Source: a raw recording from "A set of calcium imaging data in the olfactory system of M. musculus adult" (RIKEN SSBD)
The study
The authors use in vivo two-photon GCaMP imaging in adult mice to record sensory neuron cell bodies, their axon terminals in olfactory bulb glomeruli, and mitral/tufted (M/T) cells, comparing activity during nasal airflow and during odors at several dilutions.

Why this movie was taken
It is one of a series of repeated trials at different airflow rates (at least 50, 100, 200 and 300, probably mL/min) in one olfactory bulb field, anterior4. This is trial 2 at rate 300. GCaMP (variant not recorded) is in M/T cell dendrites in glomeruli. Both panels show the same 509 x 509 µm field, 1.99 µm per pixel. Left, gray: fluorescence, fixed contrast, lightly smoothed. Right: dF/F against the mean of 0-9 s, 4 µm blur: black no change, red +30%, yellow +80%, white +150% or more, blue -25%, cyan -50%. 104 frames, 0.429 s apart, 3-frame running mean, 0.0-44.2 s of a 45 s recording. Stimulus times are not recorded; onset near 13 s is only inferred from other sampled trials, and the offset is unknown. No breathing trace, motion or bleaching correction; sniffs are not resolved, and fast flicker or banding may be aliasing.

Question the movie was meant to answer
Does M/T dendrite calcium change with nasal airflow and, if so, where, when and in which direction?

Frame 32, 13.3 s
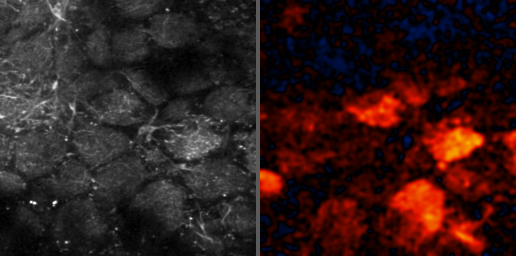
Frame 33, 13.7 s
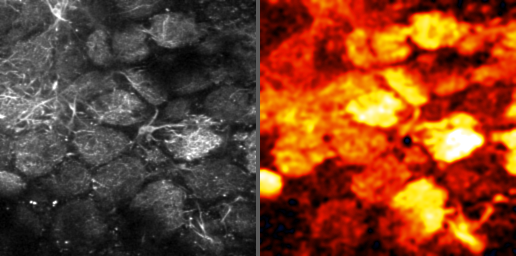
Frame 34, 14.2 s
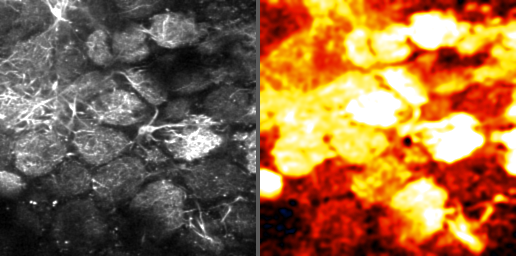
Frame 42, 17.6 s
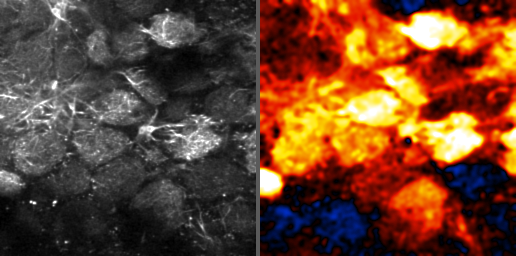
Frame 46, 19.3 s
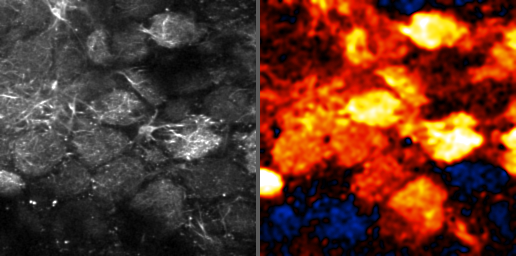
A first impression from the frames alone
Late M/T activity forms a rough negative image of the airflow response. Seen: from about 28 s the units that rise above baseline are those that were weakest or suppressed at 13.7-22 s. The round upper-left glomerulus, clearest at 31.3 s and 40-44 s, lies where the upper-left response had its weakest patch at 13.7-16.3 s. Strong responders stay near or below baseline. Known: lateral inhibition can outlast its drive. Inference: the circuit may leave an inverted trace of the stimulus for more than 15 s, too long for one intrinsic rebound burst. It could also be that spontaneously active glomeruli happen to be poor airflow responders. Earlier notes treated these units singly and did not match the upper-left unit to the response hole.

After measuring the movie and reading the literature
Two silenced glomeruli overshoot after nasal airflow stops
In four of four recordings of strong nasal airflow in one field of one mouse, two neighbouring olfactory bulb glomeruli that dimmed during the airflow became brighter than before it once the response ended, while the rest of the field did not clearly form an inverted picture of the response.

The decisive control is missing: no recording without airflow is available, so timing to airflow rests on repeats.

During strong nasal airflow most mitral/tufted glomeruli in this field brighten and a few are quieted. The first reader proposed that afterwards the field shows a rough negative of that response for more than 15 s.

In the main movie the brightening is there. Units weak or suppressed at 16-23 s sit above baseline at 28-36 s and strong responders sit near zero (ROI rho -0.57; blind tiles -0.47).

What repeats is narrower. Two bottom-left glomeruli (2 of 2, in 4 of 4 trials at 300) fall 12-25% below baseline, turn upward at 24.5-24.9 s, shortly after strong units begin to fall, peak 26-43% above baseline at 29-33 s and partly fade. Pre-stimulus SD is 3-5%. Fine structure and puncta there stay put, so focus is not the cause, and a later baseline leaves the rise at 18-32%. The tissue around them also rises 10-17%, so the change is not sharply confined.

A general negative image is not established. Among excited glomeruli, response strength does not predict the late level (rho +0.18 to -0.18). Without the bottom-left area the tile correlation in the other three 300 trials is -0.05 to -0.13. The round upper-left glomerulus rises at 28-36 s in this trial only, and the lower-right one, equally suppressed, does not rebound reliably. The same kind of rank correlation exists before the stimulus (-0.24 to -0.60 at 8.4-12.4 s), and poor responders have larger slow spontaneous fluctuations (rho -0.61). The smaller late rises are therefore probably spontaneous or recovering activity, partly inflated by baseline drift, though a modest shift remains at 300.

I withdraw an earlier suggestion that overshoot scales with flow. The 50 recording is in a different focal plane there, and the single 100 trial overlaps the 300 range for the first unit. There the second unit rises slightly without having been suppressed.

Mechanism is untested: release from lateral inhibition, return of sensory input and intrinsic rebound all fit.

The likely source paper was not readable. The closest paper opened, PMC13066794, already shows anticorrelated, long-lasting OFF responses to odors in mouse glomeruli and names rebound of suppressed glomeruli. What is left is a small airflow example in one field. No-airflow trials and blind segmentation in more fields and mice are needed.

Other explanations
1. Field-wide inverted afterimage (about 15%). For: negative rho in 4 of 4 trials at 300; four-trial mean -0.58, permutation p 0.0008; late maps agree between 300 trials (0.69-0.85); correlation persists to 44 s. Against: no gradation among excited units, weak or lost without the bottom-left in 3 of 4 trials, similar correlations before the stimulus, 2 of 4 weak with a later baseline.

2. Poor responders are simply the spontaneously active glomeruli. Likely for UL, small, tuft and LR (about 60%); under 10% as sole cause for BL. For: slow pre-stimulus SD correlates with weak response (-0.61) and late rise (0.46; 0.55 at 36-44 s); the 36-44 s map of 100_3 correlates with the 300 trials (0.35-0.60), a check. Against for BL: timing locked to offset in 4 of 4 trials, and peaks 3.5 times or more the largest pre-stimulus value. Partial correlation favours sustained response (-0.43) over spontaneous SD (+0.17), a check.

3. Focus, motion or display artefact (about 3% for BL): a check argues against it at 300.

4. Blood volume or scattered light (about 7%): not directly tested. The 10-17% rise of the surrounding ring leaves some room; stable puncta and the 26-43% size argue against it.

5. Baseline and processing. Display dF/F divides by the 0-9 s mean; pre-stimulus drift inflates the late rise of LR, small and UL and part of the rank correlation. Late dF/F is unrelated to F0 at 300 (-0.02 to -0.15), raw dF gives -0.40 to -0.58. A 3-frame mean and 4 um blur cannot create a 10 s overshoot. Unsubtracted detector offset makes percentages uncertain.

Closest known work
PMC13066794 (opened in passages), "Conserved post-odor dynamics in the olfactory systems of mice and locusts". Same: two-photon imaging of M/T dendrites in mouse glomeruli; ON and OFF patterns anticorrelated (median angle 123.8 degrees); discussion names rebound excitation of glomeruli suppressed during odor; odor information persists for many seconds. Different: 5 s odors, awake mice, 73-318 glomeruli per session; no airflow stimulus in the passages read. Left as new: only that two glomeruli in one field do this after nasal airflow without added odor.

PMC8059884 (opened in passages): MT suppression nearly always accompanied by reduced glutamate input, so return of suppressed input is an alternative to lateral inhibition. It lists mitral rebound discharge (Balu and Strowbridge 2007), not opened.

PMC7378796 (opened in passages): airflow and sniff locking, cites Iwata 2017; no offset rebound in the passages read.

PMC3610170, PMC6397952 and PMC6367436: abstracts only, not opened. An earlier odor-afterimage paper tried under PMC3761593, an id recalled from memory, is not in the open collection.

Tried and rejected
Motion, focus and gain as the cause of the BL rise; division artefact; a graded negative among excited units; UL as a repeatable part; the late rank correlation as sufficient evidence; LR as a rebounding unit; dependence of overshoot on flow rate, withdrawn after the focal-plane and baseline checks. Not possible: no-airflow trials, breathing traces, true stimulus times. The 200 trial and a second 100 trial were not opened (limit of five).

